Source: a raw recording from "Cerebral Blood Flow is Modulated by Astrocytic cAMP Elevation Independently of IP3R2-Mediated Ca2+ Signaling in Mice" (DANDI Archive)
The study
Astrocytes wrap the brain's blood vessels. The authors ask whether raising astrocyte cAMP changes vessel diameter, and whether that needs calcium release through IP3R2. The collection includes bPAC mice, controls, IP3R2 knockouts, and startle and whisker stimulation, awake or anaesthetised.

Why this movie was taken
It is one of many recordings, not chosen for what it shows. An awake female C57BL/6j mouse, about 11 weeks old, expresses bPAC, a bacterial enzyme that makes cAMP under blue light, in cortical astrocytes. Somatosensory cortex is seen from above with a one-photon macroscope. Left: fluorescence of the astrocytic cAMP indicator Pink Flamindo (brighter as cAMP rises); vessels are dark, single cells unresolved. Right: smoothed change from the first 18 s (mid-grey none, white brighter, black dimmer; ±12.3%). Blue light is on from 18.9 to 19.9 s; the even flash then is light leak. The clip is an excerpt of 600 of 1600 raw frames, four averaged per frame (0.8 s), covering 0 to 119.2 s. Blood volume, movement and bleaching also alter brightness; motion and bleaching are uncorrected. No scale is recorded, and the picture may be rotated or mirrored.

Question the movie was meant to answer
Does indicator brightness, or the appearance of the vessels, change after the blue-light pulse, and if so when, where and for how long?

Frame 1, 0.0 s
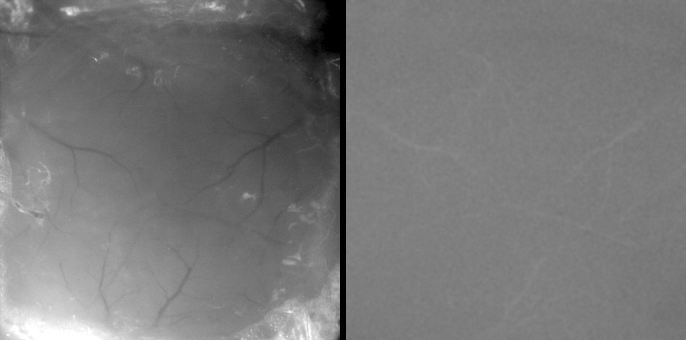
Astrocytes tile this somatosensory cortex and wrap its vessels with endfeet, so a chemical change inside them sits right beside the smooth muscle that sets arteriole diameter. Their cAMP is normally made by adenylyl cyclases, for example downstream of noradrenaline acting on β-receptors, and is removed by phosphodiesterases. Here bPAC bypasses the receptors: one second of blue light should make cAMP directly inside astrocytes, and Pink Flamindo should report it. The test is whether that rise is followed by a change in the vessels. Because haemoglobin absorbs light, the branching surface vessels appear dark against the diffuse astrocytic fluorescence, and a wider or fuller vessel should darken further.

At this moment the cortex is at rest, 19 s before the pulse. Astrocytic cAMP shows no regional departure from its baseline level, since the tissue between vessels is nearly uniform in the change map. The larger vessels, however, are traced by faint bright lines, so they absorb slightly less than their average over the first 18 s. They probably hold a little less blood, or are slightly narrower, as expected from the spontaneous tone fluctuations of an awake animal; a small shift of the brain could also contribute. Arteries and veins cannot be told apart with confidence here.

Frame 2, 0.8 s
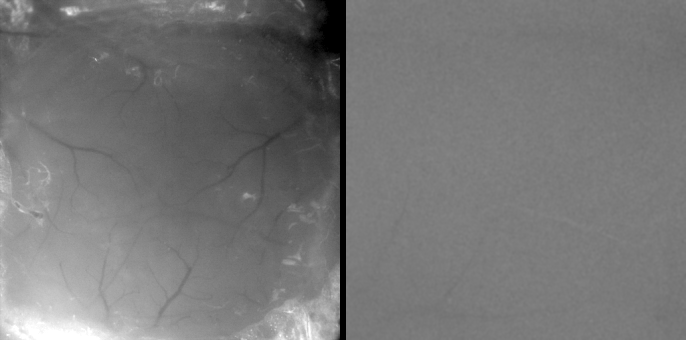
The vessels have moved back toward their average appearance while astrocytic cAMP shows no regional change. The bright traces over the large upper branches have gone within 0.8 s. One vessel crossing the lower middle of the cortex stays faintly bright, and two fine vessels beside it are now slightly darker than average.

A real tone change would mean smooth muscle relaxing and the vessels refilling, but spontaneous vasomotion in awake cortex typically cycles over about ten seconds. Losing the signal from several branches at once is fast for that. Fine branches also look slightly crisper in the raw fluorescence, so a small brain movement toward better focus is at least as likely. The earlier suggestion of less blood or narrower vessels should therefore be held more loosely. The tissue between vessels stays uniform, as expected with bPAC still unstimulated. These faint shifts give a first estimate of the fluctuation that any response to the pulse must exceed.

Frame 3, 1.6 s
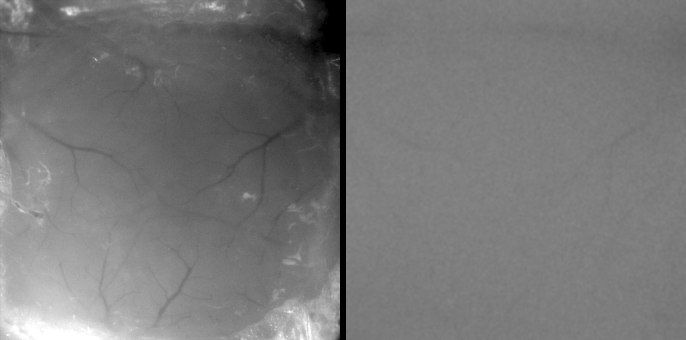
The larger surface vessels now absorb slightly more light than average, so they may be filling or widening a little, without any sign of a regional change in astrocytic cAMP. The forked vessel on one side of the cortex appears as a faint dark trace along its trunk and descending branch, with a weaker trace on the large vessel opposite. These branches have gone from brighter than average, to near average, to darker over 1.6 s. That steady direction makes a spontaneous loss of smooth-muscle tone somewhat more plausible than it seemed at 0.8 s, perhaps driven by arousal or slow vasomotion.

Movement remains a serious alternative: the lower vessel traces have faded, and a dim band has appeared along the upper margin of the window. The tissue between vessels remains nearly uniform. With bPAC still unstimulated, this is resting variability, and vessel traces this faint cannot later count as a response on their own.

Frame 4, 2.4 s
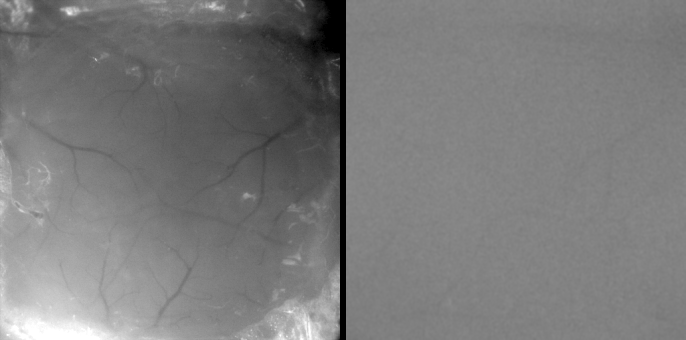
The forked vessel has stopped darkening and its trunk is easing back toward average absorption, so the slight filling suggested at 1.6 s did not build. The trunk's dark trace has weakened, the descending branch still holds a faint one, and the large vessel opposite has almost lost its trace. This is a partial fading, not a sharp reversal: over 2.4 s these vessels have gone from slightly light to slightly dark and begun to turn back. I would withdraw the added weight I gave to a steady loss of smooth-muscle tone and read it as fluctuation around a mean. Its pace, a few seconds per swing, is not too fast for vessels, since resting flow and vessel-wall oscillations in awake mouse cortex have been studied at 0.05 to 0.25 Hz (PMC12361817). A small change of focus from breathing or posture remains an alternative.

Astrocytic cAMP still shows no regional change: the tissue between vessels stays even, as expected with bPAC unstimulated. The faint dimming along the upper margin is weaker and has not spread into the cortex.

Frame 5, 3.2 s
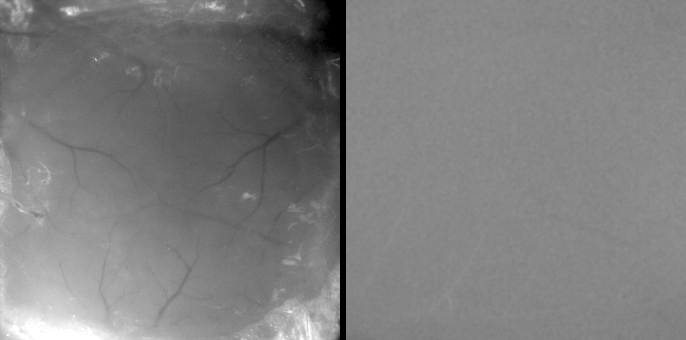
Astrocytic cAMP still shows no regional change, and the vessels are again fluctuating around their resting state. The forked vessel has lost its last hint of extra absorption, so its brief apparent filling left nothing behind. Lower in the cortex, the crossing vessel is now faintly darker than average, while a fine oblique vessel beside it is faintly brighter. This reverses the pattern at 0.8 s.

Neighbouring vessels could exchange blood volume in this way if their tone changed separately. However, the crossing vessel looks broad and blurred, so it probably lies deeper than the sharper fine branches. A small axial movement of the brain could then sharpen one while blurring the other, which I think is the likelier cause.

The dimming along the upper margin has largely lifted and the adjoining cortex is very slightly brighter. With bPAC unstimulated, this diffuse shift is too small to read as a cAMP rise; it could equally reflect movement or blood volume.

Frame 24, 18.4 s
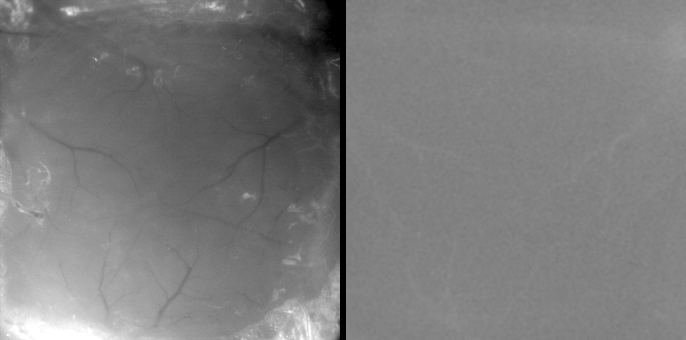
Astrocytic cAMP reaches the end of its resting period without a regional rise, leaving the cortex at a fluctuating baseline just before bPAC is activated. No even flash marks the light yet.

The largest resting swing came at 4.0 s, when the whole cortex brightened evenly by about 2% while most sharp vessels absorbed less than average, and both had reversed by 6.4 s. The same pairing recurred more weakly: vessels darkened as the tissue dimmed at 16.0 and 16.8 s, then by 18.4 s the forked vessel and the large vessel opposite show faint bright traces as the tissue lightens. Shared haemoglobin absorption would link the two in this direction, so small changes in blood volume now seem likelier than I allowed at 3.2 s. The brain does not visibly shift sideways during these swings, although slight changes of focus cannot be excluded.

The tissue is slightly dimmer than at 3.2 s, well within these swings. A brighter patch at one upper corner lies near the window edge, where movement or uneven light could produce it. A convincing response must outlast and exceed about 2% in the tissue.

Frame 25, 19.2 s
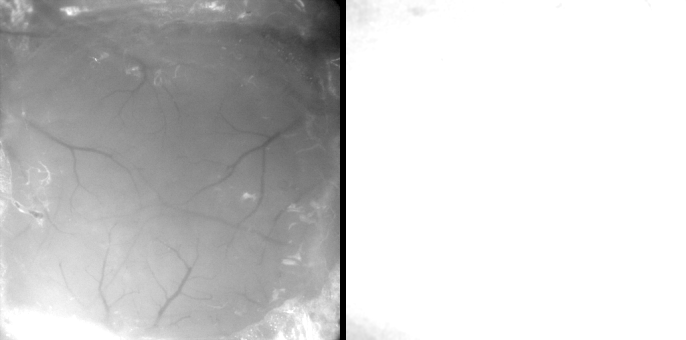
Blue light is now reaching the astrocytes, so bPAC should be switching on: its flavin-binding domain absorbs the light and releases the attached cyclase to make cAMP from ATP. In other preparations bPAC stays active for roughly ten to twenty seconds after light ends, so synthesis probably outlasts this one-second pulse, with phosphodiesterases opposing it.

None of that cAMP can be read yet. The cortex brightens almost everywhere at once, beyond the range of the change map and including tissue at the window margins, which marks leaked light rather than Pink Flamindo reporting cAMP.

The vessels also stand out more sharply, and fine branches and the crossing vessel of the lower cortex become easier to follow. Haemoglobin absorbs blue light strongly, so changed illumination explains this better than sudden filling, and the main trunks show no clear widening. The informative comparison begins once the light is off.

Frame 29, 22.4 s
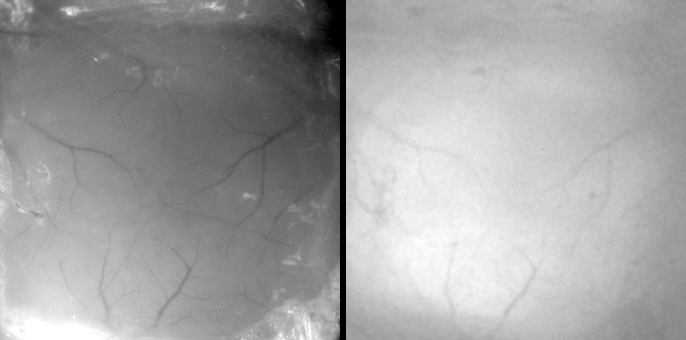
Astrocytes now show a brightening that outlasts the blue light, about 8 to 11% in the central and lower cortex and about 5% toward the margins. A real cAMP rise is the best reading, because bPAC should still be making cAMP, and in one control mouse from the same dataset given the same pulse no brightening remained by 20.8 s. Several red indicators built on mApple, as Pink Flamindo is, brighten transiently under blue light (PMC4846379), but blue light alone changed Pink Flamindo little in cultured cells (PMC5544736), so photoswitching is probably minor. The steep fall after 20.0 s is mostly the end of leaked light. The further loss of about two points from 20.8 to 22.4 s is of similar size at the centre and margins and comes as vessels darken, so added blood probably contributes.

The vessels are absorbing more relative to this tissue, suggesting early filling or dilation. The large vessel opposite the forked one shows almost no trace at 20.8 s, when the tissue is brighter still, then emerges at 21.6 s. By 22.4 s the shadows of both large vessels are about 17% deeper than at rest and those of the sharp lower vessels more than 20%, beyond any resting swing. They deepen without narrowing, sideways movement or any change in nearby debris, which argues against focus alone. No widening is resolved, and the change must persist to count as a lasting response.

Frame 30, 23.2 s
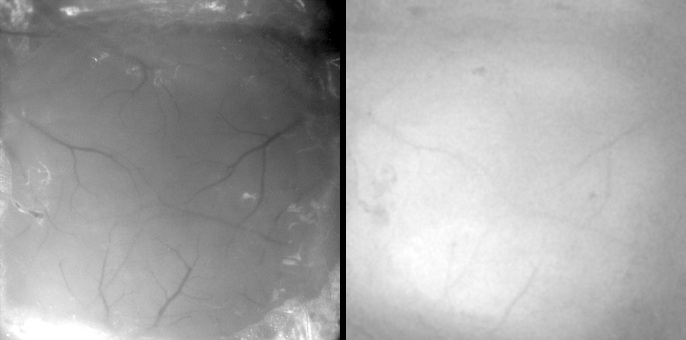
Astrocytes keep their raised Pink Flamindo signal: the decline since the pulse has paused, and the tissue is level or very slightly brighter over much of the cortex, still strongest in its lower part. A plateau fits cAMP synthesis by still-active bPAC better than a simple decay of photoswitched indicator would. However, one 0.8 s step is no larger than the resting swings.

The vessel filling suggested at 22.4 s has passed its peak but has not reversed. The forked vessel and the large vessel opposite still cast shadows about 15% deeper than at rest, while the sharp lower vessels have fallen back from more than 20% to roughly 10 to 16%. The blurred crossing vessel and an oblique vessel near it become easier to see. Vessels of different types could change tone separately, or a small axial movement could sharpen one set as it blurs the other, as at 3.2 s. Such movement would not easily keep both large vessels dark, so brief filling remains a live explanation. It could be an arousal response to the visible flash as readily as an effect of astrocytic cAMP.

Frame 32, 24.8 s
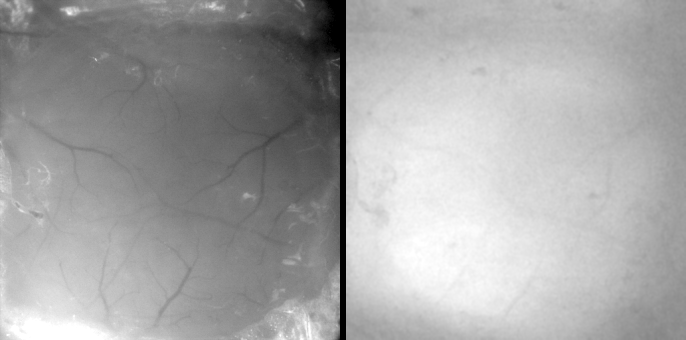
Astrocytes hold a raised Pink Flamindo signal about five seconds after the pulse, and the level seen at 23.2 s is being maintained: the tissue stays near 8% on average through 24.8 s, strongest in the lower cortex and weaker toward the margins. This strengthens the case for a plateau. It would fit bPAC still making cAMP about as fast as phosphodiesterases remove it; a bound indicator that responds slowly to falling cAMP could look similar.

The surface vessels are giving up the extra absorption they gained at 22.4 s. The large vessel opposite the forked one and the forked trunk are now only about 9% darker than at rest, some lower vessels are back at their resting level, and the descending branch and another lower vessel remain slightly dark. The filling is therefore brief, lasting a few seconds. Because the tissue stays level while these vessels lighten, the raised indicator signal does not simply mirror blood in the surface vessels, although deeper capillaries could behave differently. No lasting dilation has emerged.

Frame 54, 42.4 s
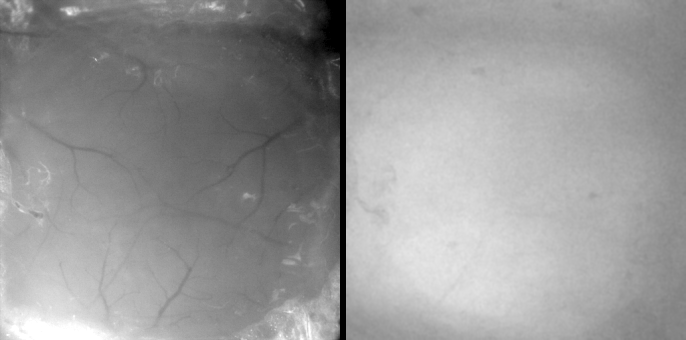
Astrocytes still hold much of their raised Pink Flamindo signal about 22 s after the blue light. The plateau lasted until about 34 s, with the tissue swinging between roughly 7 and 9%, and only then did a slow decline begin, to about 6% now. Signal stays well above rest across the central and lower cortex and is weaker toward the margins. A hold of some 12 s followed by a fall fits bPAC continuing to make cAMP after the light and then shutting off while phosphodiesterases clear it. A control mouse in the same dataset showed no raised signal over this period, which argues against an indicator photoproduct. Every region has lost a similar 2 to 3 points since 24.8 s, so bleaching or a general change in blood volume may add to the decline.

The surface vessels show no sustained response. Their extra absorption had faded by about 28 s, and the forked vessel and the one opposite now have almost no trace. A fine oblique line in the lower cortex comes and goes, like the earlier flicker. Small diameter changes, or changes in deeper vessels, could escape this view.

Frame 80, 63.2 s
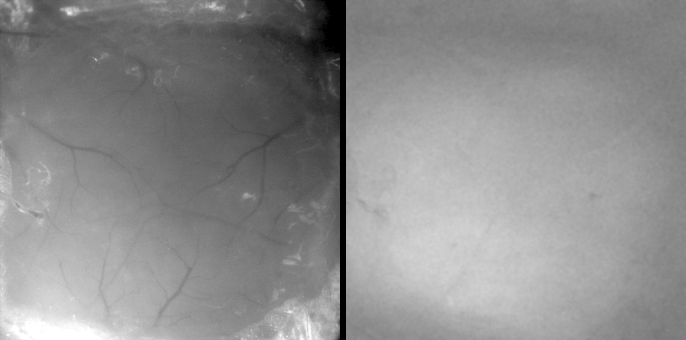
Astrocytes still hold a raised Pink Flamindo signal about 43 s after the blue light, strongest in the central and lower cortex, while the upper margin is back close to rest. The tissue is dimmer than at 42.4 s, but part of that difference is short-term: at 60.8 s it was nearly as bright as at 42.4 s, then dropped within two seconds. The underlying decline is therefore slow, as if phosphodiesterases were clearing cAMP only gradually after bPAC should have shut off. Bleaching could also shape it.

The surface vessels show no sustained filling. The forked vessel and the one opposite absorbed slightly less at 60.0 and 60.8 s, then moved back toward rest. The tissue peaked with them, as at 4.0 s, so a brief fall in blood volume may explain both, although movement remains possible. With vessels again near resting absorption, no lasting diameter change is resolved here.

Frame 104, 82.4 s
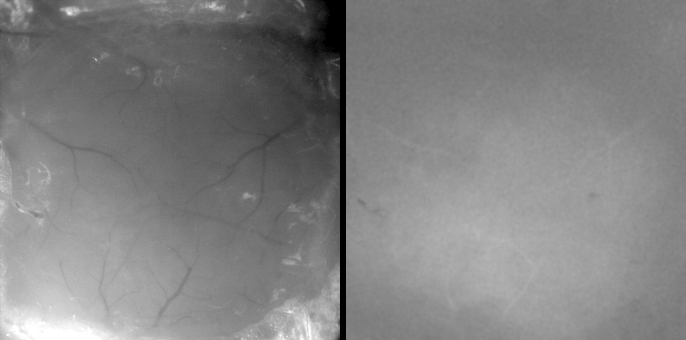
Astrocytes are losing their raised Pink Flamindo signal, now about 63 s after the blue light, but have not fully returned to rest. The loss was not smooth: the tissue rose briefly to about 5% at 74.4 s, fell to about 2% by 78.4 s and has stayed near that level. The central and lower cortex remains modestly brighter than before the pulse, while the upper and lower margins are near baseline. Since 63.2 s the fading is deepest on one side, around and below the large vessel opposite the forked one, where about 4 points were lost against about 1 in the lower cortex of the other side. It fits phosphodiesterases clearing cAMP after bPAC has shut off, with local differences in clearance or expression possible; bleaching or regional blood volume could also shape it.

The surface vessels show no sustained filling. Bright traces on both large upper vessels were clearest around 74.4 s, as the tissue peaked, faded as it dimmed, and are faintly back now. That pairing supports a brief fall and return of blood volume as part of the 74 to 78 s swing, although brief narrowing or movement remains possible.

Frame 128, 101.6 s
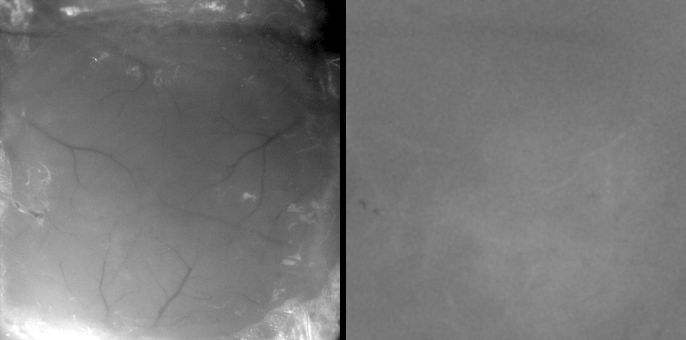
Astrocytes have now lost most of their raised Pink Flamindo signal, about 82 s after the blue light. Only a weak remainder lies in the central cortex, extending toward one side. The lower cortex on the other side, among the brightest tissue at 82.4 s, has faded more and contains a dim patch that lasts through several frames. This fits phosphodiesterases having cleared most of the cAMP. However, the upper margin and one side now sit at or slightly below rest, which a cAMP return alone would not predict. Bleaching, or extra blood in deeper vessels, probably contributes, so the signal's decay is not a clean measure of cAMP clearance.

The large upper vessels again carry faint bright traces, shifting in strength between branches from frame to frame, while lower traces fade. Their recurrence leaves slight narrowing possible, but slow focus drift would look similar. This is opposite to lasting dilation, and no clear calibre change is resolved.

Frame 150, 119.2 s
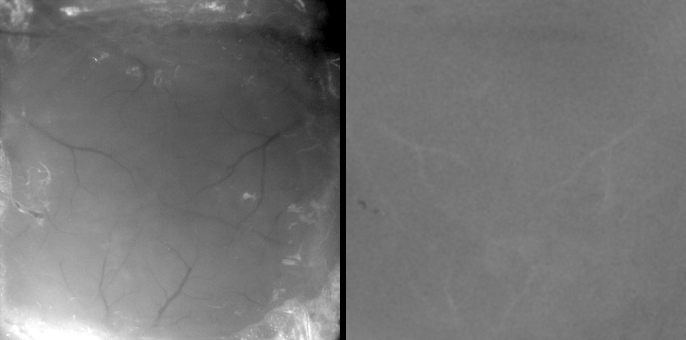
Astrocytes have lost nearly all of their raised Pink Flamindo signal by about 99 s after the blue light. The central cortex, still faintly bright at 101.6 s, is now slightly below rest, leaving only a weak relative excess in the lower centre. This fits phosphodiesterases having returned cAMP close to its starting level. The slight dimming of about 1% across much of the window more likely reflects bleaching or blood volume than cAMP falling below baseline. A control mouse in the same dataset dimmed by 3 to 4% over a recording of the same length, so a small residual cAMP rise could be hidden.

The surface vessels still show no lasting dilation. Bright traces on both large upper vessels almost vanish at 116.8 s, then return by 118.4 s with lower branches, as the tissue lightens slightly. That speed argues against the slow focus drift I suggested at 101.6 s; brief blood-volume changes or movement fit better. Averaged over this interval the vessel shadows are roughly 4 to 10% shallower than before the pulse, but the control vessels also lightened by about 4%, so constriction is not established. Overall, the indicator was already high when the light ended, held for some 15 s and then decayed slowly, with no resolved, sustained change in vessel calibre.

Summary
Astrocytes contact cortical vessels through endfeet, so cAMP made inside them could influence the smooth muscle that sets vessel diameter. bPAC makes cAMP under blue light, phosphodiesterases remove it, and Pink Flamindo reports the balance. From 0 to 18.4 s the cortex was at rest: tissue and vessels swung together by up to about 2% in the tissue, with no regional rise. Blue light arrived at 18.9 s, and leaked light swamped the 19.2 s frame and part of the 20.0 s frame. Once the light was off, the indicator was already far above rest, so its true rise was not seen. The signal held near 8% from 22.4 to about 34 s, strongest in central and lower cortex, then declined: about 4% at 63.2 s, 2% at 82.4 s and near or slightly below rest by 101.6 to 119.2 s. This fits cAMP synthesis that outlasts the pulse, followed by slow clearance, with bleaching and blood volume adding to the late part. Most sharp surface vessels darkened briefly, peaking at 22.4 s, then returned to their resting range by about 28 s; no lasting dilation or constriction followed.

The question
The movie answers partly. Indicator brightness clearly rises after the pulse. It falls to half its plateau at about 65 s and enters the resting range at about 92 s, so it lasts roughly 70 to 80 s, or longer if bleaching hides a residue. The rise is widespread, strongest in central and lower cortex and weak toward the margins. Astrocytic cAMP is the likely cause: one control mouse in the same dataset, given the same pulse, showed the leak but no brightening from 20.8 s onward, and blue light alone changed Pink Flamindo little in cultured cells (PMC5544736). A single control cannot exclude every indicator artefact. Vessel shadows at 22.4 s were about 16 to 26% deeper than at rest, against resting swings of up to about 12%, and most of this faded by 25 to 28 s. Late in the movie the shadows were roughly 4 to 10% shallower than at rest, but control vessels lightened too. No sustained vessel response is resolved, though small or deep diameter changes could be missed.

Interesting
1. The response is uneven: at 22.4 s and 63.2 s central and lower cortex exceeds the margins. Astrocytes there may express more bPAC or indicator, or receive more light. I am confident of the pattern, not the cause. Mapping expression and light intensity, or uniformly raising cAMP with forskolin, would test this.

2. The decline is not smooth: mean brightness drops from about 5% to 2% between 74.4 and 78.4 s and stays lower. Vessels were lightest around the tissue peak and darkened as it dimmed, so part of the drop is probably the reversal of a blood-volume swing and not a sudden step in cAMP clearance. The fading is also patchy, deepest beside the large vessel opposite the forked one. Confidence is high for the drop, low for its cause. Pupil and movement recording, with haemoglobin-corrected imaging, would help.

3. Several vessels darkened together between 20.8 and 22.4 s, then recovered over about five seconds. Their shadows deepened without narrowing or shifting, which favours brief filling over a focus change, but does not separate an arousal response to the flash from an effect of cAMP. Other awake bPAC mice in the dataset also showed darker vessels after the pulse, with different timing, while the control did not clearly do so; brighter tissue around a vessel can itself deepen its shadow. Confidence is moderate for the event, low for its cause. Repeated pulses in bPAC-negative mice, with labelled plasma and two-photon diameter measurements, would distinguish these.

